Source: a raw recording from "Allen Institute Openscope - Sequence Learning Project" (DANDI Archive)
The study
Head-fixed mice on a running wheel passively watch three 2 s natural movie clips (A, B, C) while a multi-plane two-photon microscope images four visual cortical areas at two depths each. It asks whether cortical neurons come to predict a learned sequence, and whether this is common to several areas.

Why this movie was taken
It is one of many recordings, made before, during and after training, and was not chosen for what it shows. It comes from a training session with no earlier one on record: fixed order A-B-C, repeats 245-255 of 500, 24 min in. Awake female mouse 687158, 127 days old, Cux2-CreERT2;Camk2a-tTA;Ai93(TITL-GCaMP6f); primary visual cortex, 174 µm deep. GCaMP6f in upper-layer excitatory neurons brightens when a cell fires. Left: fluorescence. Right: dF/F against each pixel's median in this clip, 0% black to +53% white; flickering speckle is noise. 142 frames over 59.32 s, 4 raw frames averaged each (about 0.4 s); 1.21 µm per pixel; smoothed, motion-corrected by the authors. Clips run back to back: C at 0.8 s, A 2.8, B 4.8, and so on every 2 s. Running speed is 0 to 1 cm/s throughout.

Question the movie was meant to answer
Which cells change brightness, when, and is there any relation to the clip on screen?

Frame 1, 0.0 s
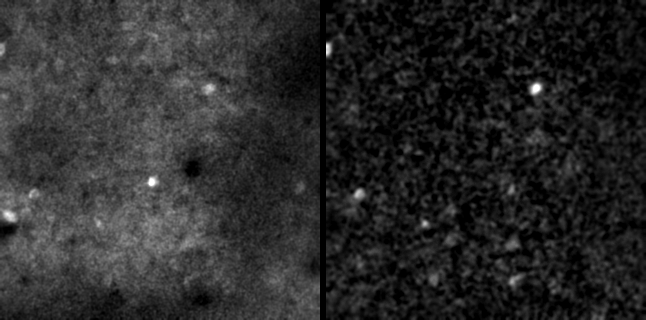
These are layer 2/3 excitatory neurons of mouse primary visual cortex, embedded in a mesh of their own dendrites and axons. They receive visual drive from layer 4, along with local and feedback input, while inhibitory neurons, unlabelled here, keep their firing sparse. Spikes open calcium channels, and the calcium entering the cell brightens GCaMP6f, which in other work fades over several hundred milliseconds, so each flash outlasts its spikes. The diffuse glow is mostly neuropil; the dark round gaps are probably blood vessels. The experiment asks whether cells merely respond to features in each clip or come to anticipate the next one in the fixed A-B-C order; the mouse has already seen about 245 repeats today.

Clip B is about 1.2 s in, and the population is mostly quiet. One soma in the upper part of the field is strongly above its own median, as is another at the left edge; a ring-shaped cell at lower left, its nucleus probably excluding the indicator, is moderately raised. These cells probably fired within the last second. The brightest cell in raw fluorescence, beside a dark gap near the centre, barely registers in dF/F, so its brightness reflects a high baseline rather than a burst now. One frame cannot tie any cell to B.

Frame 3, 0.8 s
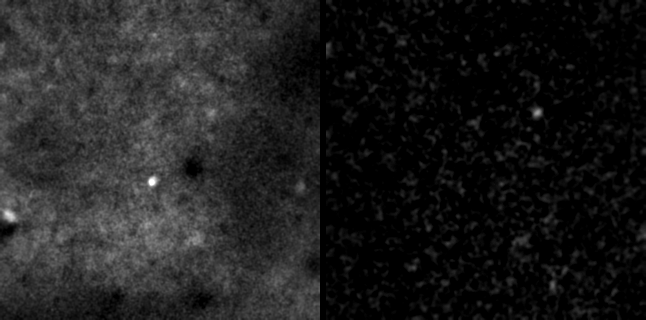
The cells active in mid-B fall silent while others fire briefly, so late B is carried by a changing handful of neurons. The upper soma falls from its strong peak to a faint trace within 0.4 s and then to baseline, the left-edge cell fades over both steps, and the ring-shaped cell at lower left is already back at baseline by 0.4 s. This probably reflects calcium being pumped out and buffered after spiking stops.

Two other cells brighten at 0.4 s: a soma just below the upper one, still raised now, and a ring-shaped cell in the lower middle, gone one frame later, probably after only a few spikes. The neuropil dims too, perhaps as shared input wanes, though noise or a frame-wide brightness shift could contribute.

C is only now starting, so the soma still raised began firing before it. That could be a response to late B, anticipation of C or spontaneous firing; one pass cannot separate them.

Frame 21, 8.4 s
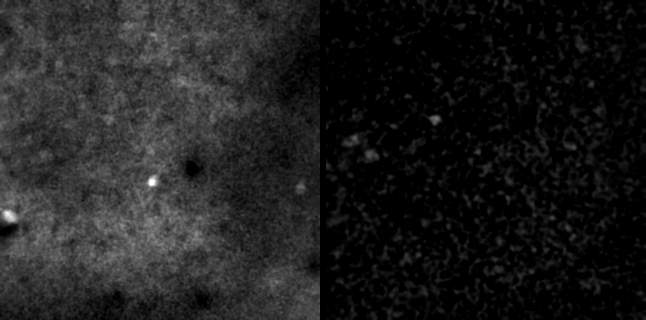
Different small groups of layer 2/3 cells fire in each clip, and the first repeats offer hints of clip-locked firing. One soma in the upper left is raised at 2.1 s, 1.3 s into C, and bursts at 8.0 s, 1.2 s into the next C; its weaker signal now, 1.6 s into the clip, is probably calcium being cleared. The upper soma from the first pass is bright again at 5.9 s, 1.1 s into B, the phase of its earlier peak. Both fit visual responses to particular movie features, though two passes cannot exclude chance.

Clip A recruits cells in succession. An upper-right soma rises within the first 0.5 s, peaks 0.6 s into A and is still raised at 1.4 s, so it probably keeps spiking rather than giving one short burst. By then a left-of-centre soma fires strongly, together with somata at the right edge, near the bottom and at the left edge; the last was also active in the first B, so it is not tied to one clip. Nearly all of this signal is gone by 4.6 s.

A small soma below and right of the central gap fires from 1.1 to 1.9 s into B. Nothing here separates anticipation from sensory drive.

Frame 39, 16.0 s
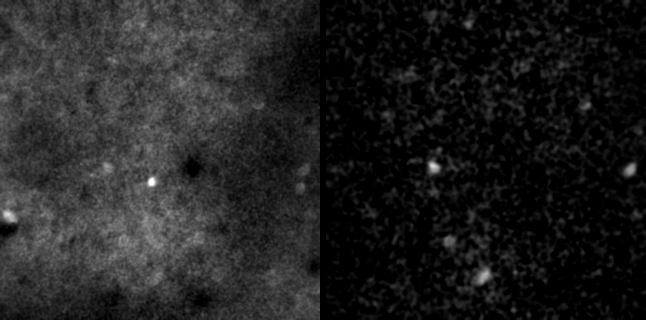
Clips A and C now recall cells from their earlier passes, so clip-locked firing becomes likelier. The upper-right soma that flashed in the first A is strong at 9.3 s, 0.5 s into A, and again at 15.1 s, 0.3 s into the next A; it is silent through the B and C between and fading now.

The later-A somata left of centre, at the right edge and near the bottom are up together at 10.1 s, 1.3 s into A, and again now, at 1.2 s, close to the phase at which they first appeared. Three passes in a row make chance less likely and fit a common visual drive from that part of the movie, distinct from the feature early in A that probably drives the upper-right cell.

The upper-left C soma fires 1.1 s into C, at 13.9 s, more strongly than at 8.0 s, and is still raised 0.4 s later. This is its third C in a row at nearly the same moment. B is less consistent: its upper soma stays quiet, while a lower-left soma flashes 1.4 s in, at a place that was silent in the earlier Bs.

Few somata are raised at 10.9 s, just after a clip change, or at 14.7 s, just before one, so no strong anticipatory firing shows here.

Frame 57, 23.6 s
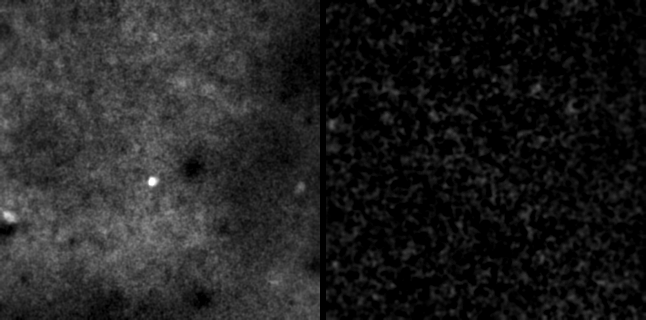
The later part of clip A again drives its group of layer 2/3 cells. The left-of-centre soma rises 1.1 s into A and peaks at 1.5 s, with weaker signals near the bottom and at the right edge, as in all three earlier As. The bottom soma is less selective, since it also fires 1.4 s into C, at 20.2 s, more strongly than in A. The recurrence of the other two fits a visual drive from that part of the movie.

The upper-right A cell also returns: silent late in C, strong 0.2 s into A, highest at 0.7 s and faint by 1.5 s. Its rise within the first frame of A could be a fast onset response or firing begun at the change; 0.4 s averaging cannot tell. Two neighbouring left-hand somata fire with it, one of them where the ring-shaped cell lay in the first B, perhaps through shared input.

The upper-left C soma fires from 1.0 to 1.8 s into C, its strongest response so far and its fourth C in a row, alongside a new upper-right cell that starts at 0.6 s. In B the upper soma returns only weakly, around 0.9-1.3 s. Now, 0.8 s into the next B, no soma stands out clearly and only the neuropil has begun to brighten.

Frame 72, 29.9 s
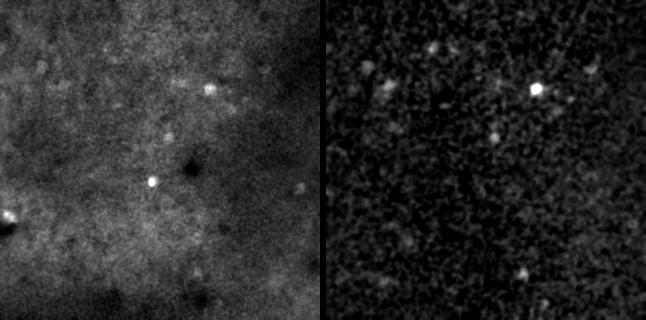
Clip B recruits its best-supported cell again: the upper soma is strongly active now, 1.1 s into B, in its fifth of six Bs. It was only weakly raised 1.2 s into the previous B and gone 0.4 s later, which fits brief tuning to one moment of the movie with a response that varies in size.

Clip A changes most. The upper-right A cell and the later-A somata left of centre and at the right edge, active in all four earlier As, stay silent together, so a shared cause such as a shift in gaze or arousal is likelier than separate failures. Other cells fire instead, first two in the lower left, then an immediate neighbour of the left-of-centre cell. Above the central dark gap, one soma brightens from 1.0 to 1.4 s and its neighbour joins at 1.4 s, then holds a high plateau until 0.2 s into B and stays raised at 0.6 s. That plateau needs continued spiking, so the neighbour fires across the A-to-B change; the weak signal now is probably leftover calcium. Late-A drive, a response to B and anticipation all remain possible.

An upper-right soma fires 0.9 s into C, as in the last C, but the upper-left C cell fails for the first time.

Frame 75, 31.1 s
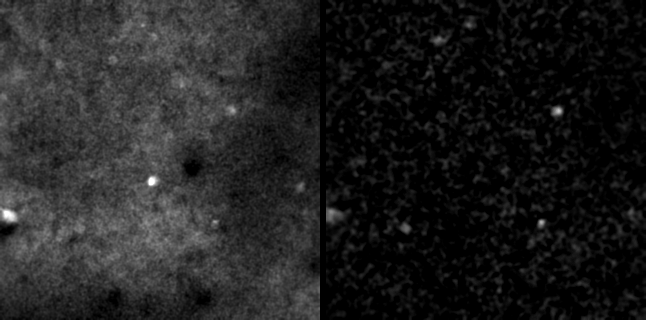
Late B passes from one set of cells to another, and a cell known from C starts firing before C arrives. The upper soma drops from its 1.1 s peak to a weak signal at 1.5 s. The upper-right soma that fired in the last two Cs is weakly raised by then, peaks at 1.9 s and is dimmer, though still raised, 0.3 s into C. In those Cs it rose only about 0.6-0.9 s after onset. Firing earlier could be anticipation of C in the fixed order, a response to late B or chance; one pass cannot separate them. It is a different cell from the soma just below the upper one that fired at this phase in the first pass, so no fixed sequence of cells is replayed.

Other cells mark the 1.5 s moment. A lower-left soma flashes strongly with two upper-left somata, and all three largely fade within 0.4 s. One of the upper-left pair also fired late in the second and third Bs, which favours a late-B feature. The small soma below and right of the central gap brightens late in B, as in the second B, and persists into C, probably partly as residual calcium.

The neuropil, brightest so far at 1.5 s, dims across the B-to-C change, as in the first pass, consistent with waning shared input.

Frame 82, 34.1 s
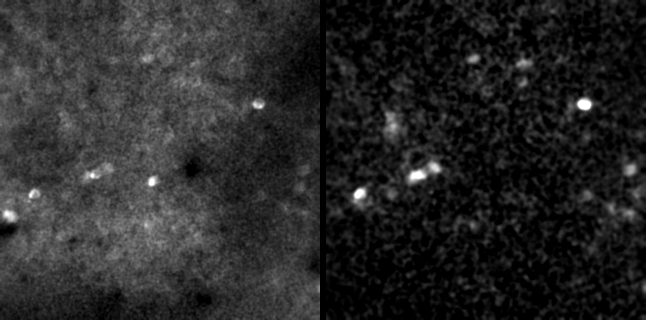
Clip C gives way to clip A, and each again drives its own layer 2/3 group. The upper-right soma that started late in B stays active through 1.2 s into C. By then several upper-left somata fire together, including the earlier C cell, and a lower-right soma peaks far above baseline. Nearly all have faded by A onset, when one bottom soma flashes; it was near baseline 0.4 s earlier, so it fires at the change itself rather than carrying calcium from C.

A different upper-right soma, the A cell that failed on the last pass, is silent at that onset, then strong at 0.4 s and still strong at 1.3 s. This favours a visual response over firing begun in C. Its persistence suggests continued spiking, since other cells lose most of their signal within one or two frames, like the upper soma that flashes 0.9 s into A, as it did more weakly in earlier As.

The left-of-centre and right-edge somata, also absent from the last A, return at 1.3 s, supporting the later-A group, though its bottom member is not clearly raised. The left-of-centre cell's immediate neighbour starts at 0.9 s and is brighter by 1.3 s; it also fired 1.0 s into the last A, so adjacent cells need not respond together. A farther-left soma fires at 0.4 and 1.3 s, nearly silent between, so two moments in A may drive it.

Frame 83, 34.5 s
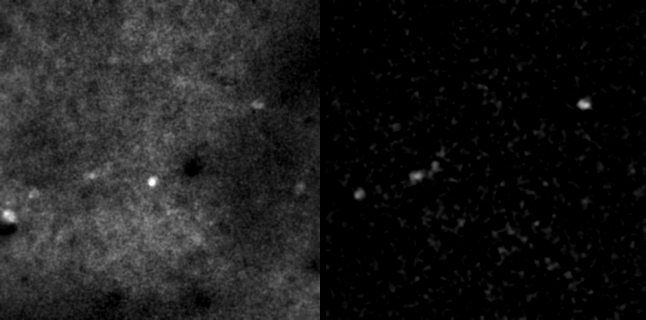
Late A ends in shared quiet: 1.7 s into the clip, every soma that stood out 0.4 s earlier has dimmed and no new one clearly fires. The upper-right A cell, the left-of-centre pair and the farther-left soma keep only part of their signal, while the right-edge soma and the weaker upper ones sink into the noise. This graded fall fits spiking that has slowed or stopped while calcium is cleared, with the strongest responders outlasting the rest. Local inhibition or a less effective part of the movie could be responsible.

The neuropil falls with the somata, as it did at the end of each of the five earlier As. A drop that repeats at one moment of the movie points to waning shared input rather than tissue motion, though stray light from the screen could add to it.

The large burst above the central gap, seen 1.8 s into the previous A, has no counterpart at nearly the same phase, so it was unreliable or unrelated to A. B is 0.3 s away, and no soma here shows anticipatory firing.

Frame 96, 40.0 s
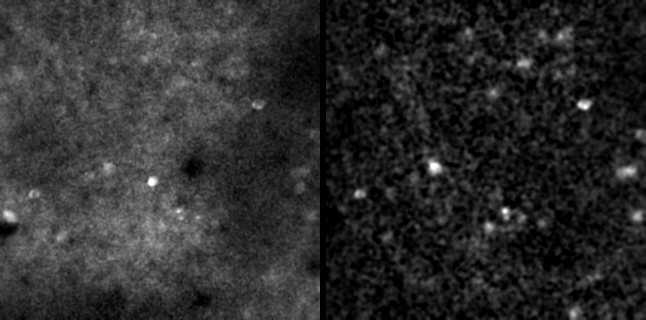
Clip A now recalls most of its group, the clearest recurrence so far. The upper-right A cell, silent 1.5 s into C, is very strong 0.3 s into A and still raised now, at 1.2 s. The left-of-centre and right-edge somata are up together, as in five earlier As, and the farther-left soma again shows a faint early and a stronger later signal. The bottom member does not join; other lower somata fire instead. Such matched timing favours sensory drive, though one right-edge soma was already raised late in C.

B began quietly, its upper soma at most weakly raised at 1.0 s while a soma low on the left fired from 1.0 to 1.4 s. The upper-right cell that led C on the last pass does so again, raised 1.4-1.8 s into B and fading in early C, so late-B drive or anticipation of C gains some support. The left-of-centre cell sits among at least three adjacent somata: the middle one fires late in B and into C, while the right one dominates now, so neighbours probably have different tuning.

The soma above the central gap that burst in late A fires 0.2 s into C and remains raised at 1.5 s, probably with continued spiking. Several upper-left cells join late, but the recurrent C cell is not clearly raised.

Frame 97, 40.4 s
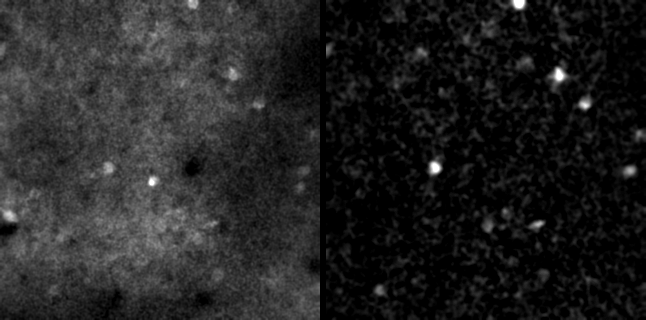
Late A hands over between cells rather than ending in the shared quiet seen on the last pass. By 1.6 s into the clip, two somata not clearly raised 0.4 s earlier fire strongly: one at the top edge and one just above and left of the upper-right A cell. Rising from near baseline to such a peak within one frame suggests a short burst of spikes. Neither had a clear counterpart at 1.7 s into the previous A, so they may be unreliable responders or firing spontaneously.

The earlier group changes unevenly. The left-of-centre soma brightens further, and the upper-right A cell and a right-edge soma keep most of their signal, probably through continued spiking. The lower right-edge, farther-left and bottom somata fall to about baseline. A small soma below and right of the central gap brightens as its neighbours fade.

The neuropil dims again, as it has late in every A, consistent with shared input waning there. Individual cells can evidently still fire strongly during that decline.

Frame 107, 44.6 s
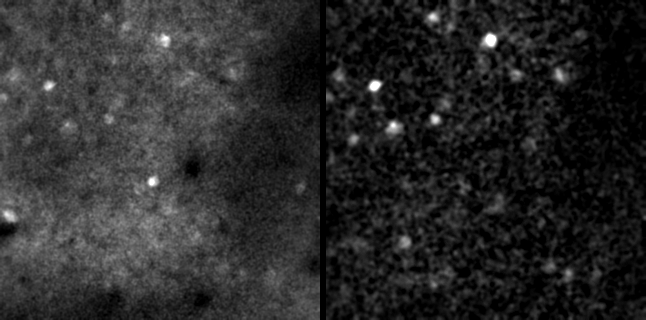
Clip B is carried mainly by its upper soma, then clip C recruits its own layer 2/3 group. Two lower somata flash as A gives way to B, and the late-A cells are back near baseline 0.4 s in. The upper B soma rises at 0.9 s, peaks at 1.3 s and is weak by 1.7 s, when the small soma below and right of the central gap joins weakly, again in late B.

In C, one upper-left soma is already active 0.1 s in, grows to 1.4 s and is still strong now, at 1.8 s, probably through continued spiking. Beside it, the C cell seen in most earlier Cs fires strongly at 1.0-1.4 s, its usual phase, and is partly cleared now. A lower-right soma fires with it, repeating its mid-C response, which favours visual drive. Several other upper somata have risen by now. The upper-right cell that led C on the last two passes is silent in both late B and C, which weakens the case for steady anticipation.

The neuropil brightens late in C, so shared input need not wane before a clip change. The upper-right A cell stays silent 0.2 s before A, but its neighbour from late A is active, so that neighbour is not A-specific. Late-C drive and anticipation remain inseparable for the newly active cells.

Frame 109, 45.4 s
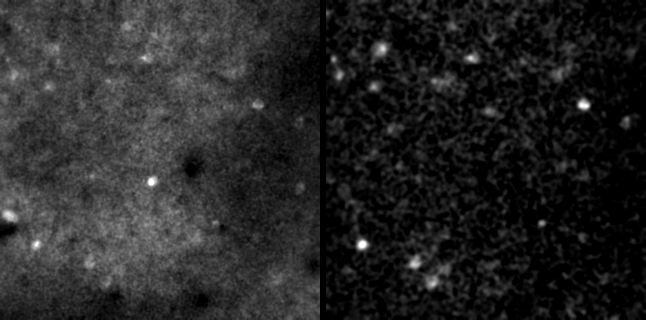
Clip C's group gives way to clip A's within 0.6 s of A's start, and the upper-right A cell again follows A's onset. Silent before A, it is raised 0.2 s in and stronger now at 0.6 s, matching its early-A timing in several passes. Starting from baseline makes carry-over from C unlikely, but cannot exclude help from expectation.

The late-C cells decay at different rates. The strongest upper soma dims and then reaches baseline, while the upper-left soma active since C's start keeps some signal and the recurrent C cell beside it nearly disappears, probably as spiking stops and calcium is cleared. The A cell's neighbour, active before A, peaks at 0.2 s and then fades, so it bridges the change.

A left-edge soma flashes at 0.2 s, then a lower-left soma, two somata near the bottom and one at upper left strengthen, suggesting successive recruitment. The small soma below and right of the central gap is weakly active too, so its firing is not specific to late B.

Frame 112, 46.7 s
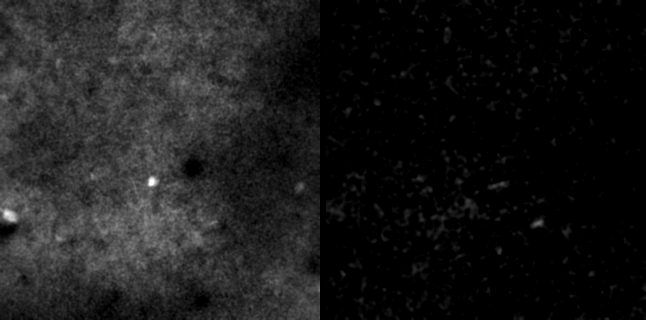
Clip A's population falls into a field-wide quiet just before B, after late A briefly recruits two cells. The upper-right A cell is already weak at 1.1 s, sooner than on the last passes, while the neuropil is broadly raised, so shared input probably outlasts this cell's firing. At 1.5 s an upper-left soma without a clear A history rises to a strong signal, and the small soma below and right of the central gap flashes, as it did more weakly late in the last A. The left-of-centre and right-edge somata that usually mark later A stay silent, so only the early part of A's group answers this time. One soma near the bottom fades gradually from early A, consistent with calcium being cleared.

Now, 1.9 s into A, both late cells have all but vanished and the neuropil has dropped with them, as late in every earlier A. A loss that recurs at one moment of the movie, without a measurable shift of the field, points to waning input or inhibition rather than tissue motion. No soma stands out with 0.1 s of A left, so nothing suggests anticipation of B on this pass.

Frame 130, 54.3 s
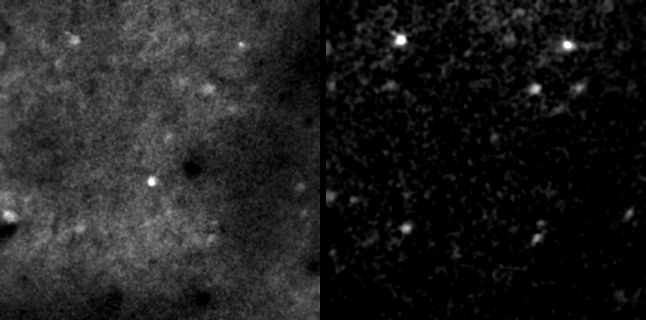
Late B again recruits its own cells. The upper B soma, silent in the previous B, returns strongly 1.1 s into B and is fading now, at 1.5 s, as an upper-left and an upper-right soma fire. Both fired together 1.5 s into B at 30.3 s, and the upper-left one late in several other Bs, which favours drive by a particular movie feature. In the previous B only the neuropil rose at 1.2 s, and one central soma flashed at 1.6 s.

C lost its recurrent upper-left cell; the upper-right cell that sometimes leads C fired 0.8 s in and was still raised at A onset. In A, the upper-right, left-of-centre and right-edge cells stay silent together, as in one earlier A, while the left-of-centre cell's neighbour fires at 0.9 s, as it did then.

The main event follows 1.4 s into A, when four somata burst at once: an adjacent pair above the central gap, one higher up and one just below the gap. One of the pair holds a high plateau to 0.6 s into B, is weaker at 1.1 s and keeps only a trace now, so it fires across the A-to-B change. The same pair did this in the earlier A that lacked the usual cells. Late-A drive, a response to B, anticipation or a shift of gaze could each explain it.

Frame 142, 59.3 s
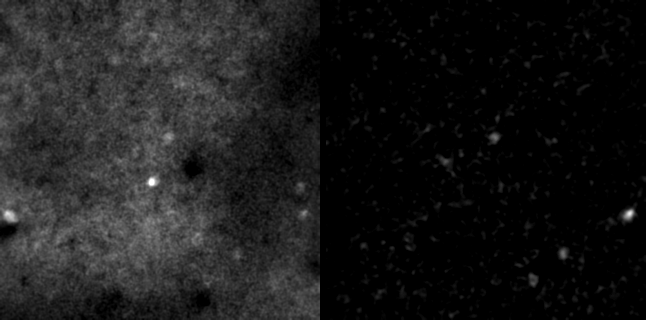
The soma above the central gap fires in two separate bursts, one peaking 0.7 s into C and one climbing from 1.3 s into A to a peak 0.1 s into B. It is at most faintly raised at A onset and silent at 0.8 s into A, so the second burst needs new spikes rather than leftover calcium. This is its third burst across the A-to-B change, but it has fired in C twice as well, so late-A drive or anticipation of B alone cannot explain it. Now, 0.5 s into B, it is fading.

The upper-right A cell and the left-of-centre and right-edge somata are silent throughout this A. All three of this soma's late-A bursts came in As in which that group was silent, so the two may alternate, perhaps because a shift of gaze brings other parts of the movie into these cells' receptive fields, or because arousal changes; neither is recorded here.

The upper-right cell that sometimes leads C was raised again 1.9 s into B, while the recurrent upper-left C cell failed. Late B's cells had mostly gone 0.3 s into C, with the neuropil dimming again. A right-edge soma, weakly active late in B and in early C, dominates early B now, so its tuning is loose and anticipation remains unproven.

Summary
Layer 2/3 excitatory neurons combine layer 4 visual drive with local and feedback input, and inhibition probably keeps their firing sparse. Calcium entry during spiking brightens GCaMP6f, and the signal fades as calcium is cleared. Through the clip, small groups of cells flashed and gave way to others, often within one or two frames. B's upper soma peaked 1.1-1.3 s into B in six passes, two of them weakly. A's upper-right cell fired early in seven of ten As, and left-of-centre and right-edge cells followed 1.2-1.6 s into six of them. One upper-left cell fired 1.1-1.4 s into six of ten Cs. Responses were unreliable, and A's cells failed together in the As starting at 26.8, 50.8 and 56.8 s. The neuropil rose in mid-B and fell at the end of every A. The darkest areas changed less than half as much, so most of this is tissue signal, though stray screen light may contribute.

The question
Partly answered. Many somata change brightness, and their timing is related to the clip. Of 82 clearly active cells, 33 repeated their timing across the 6 s cycle (p ≤ 0.01, phases shuffled between passes), against 0-3 when the same test assumed a wrong cycle length and 6 of 82 random spots at the true one, probably through neuropil. Main examples are the upper-right cell in early A, left-of-centre and right-edge cells in later A, the upper soma in mid-B, an upper-left cell late in B (6.7, 12.6, 30.3, 54.3 s) and another in mid-C (8.0, 13.9, 20.2, 32.0, 44.2 s). Others cross clips: the ring-shaped cell in B at 0.0 s is the farther-left A cell of 34.1 s. This favours visual drive. In a random-order recording of the same mouse six days later, a cell at the C cell's position fired 1.1-1.3 s into five of nine Cs, after A, B, C or grey alike, so it needs no anticipation. Anticipation is unresolved for one upper-right cell that fired before C at 30.7, 36.2 and 54.7 s, because the fixed order confounds it with late-B drive. In other work on mouse V1, layer 2/3 activity rose when an expected image was omitted (PMC10849505), so omitting C would be the test.

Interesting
1. Adjacent left-of-centre somata, about 22 µm apart, have different timing: the right one fires in later A, while the middle one fires earlier in A, in other passes, and once from late B into C. This fits locally mixed tuning, although mouse V1 is not strictly "salt-and-pepper" (PMC4974656). Confidence is moderate; averaging all 500 repeats with neuropil subtracted would test it.

2. The upper-right, left-of-centre and right-edge A cells fail together in three As, and only in those does a soma above the central gap burst late in A, at 28.6, 52.6 and 58.5 s. A shift of gaze or arousal could swap one group for the other; adaptation of single cells would not. Confidence is low, as this rests on three passes noticed afterwards. Eye position and pupil size across all repeats would test it; running was near zero throughout.

3. The soma beside the central gap remains very bright in raw fluorescence yet shows almost no dF/F flash, from 0.0 to 59.3 s, and a bright soma sits in the same place in recordings one and six days later, so it is not dying quickly. It could be firing tonically, overexpressing the indicator, or stably overloaded with calcium. Cell-attached recording, a calcium-independent excitation wavelength and a check for nuclear filling could separate these.

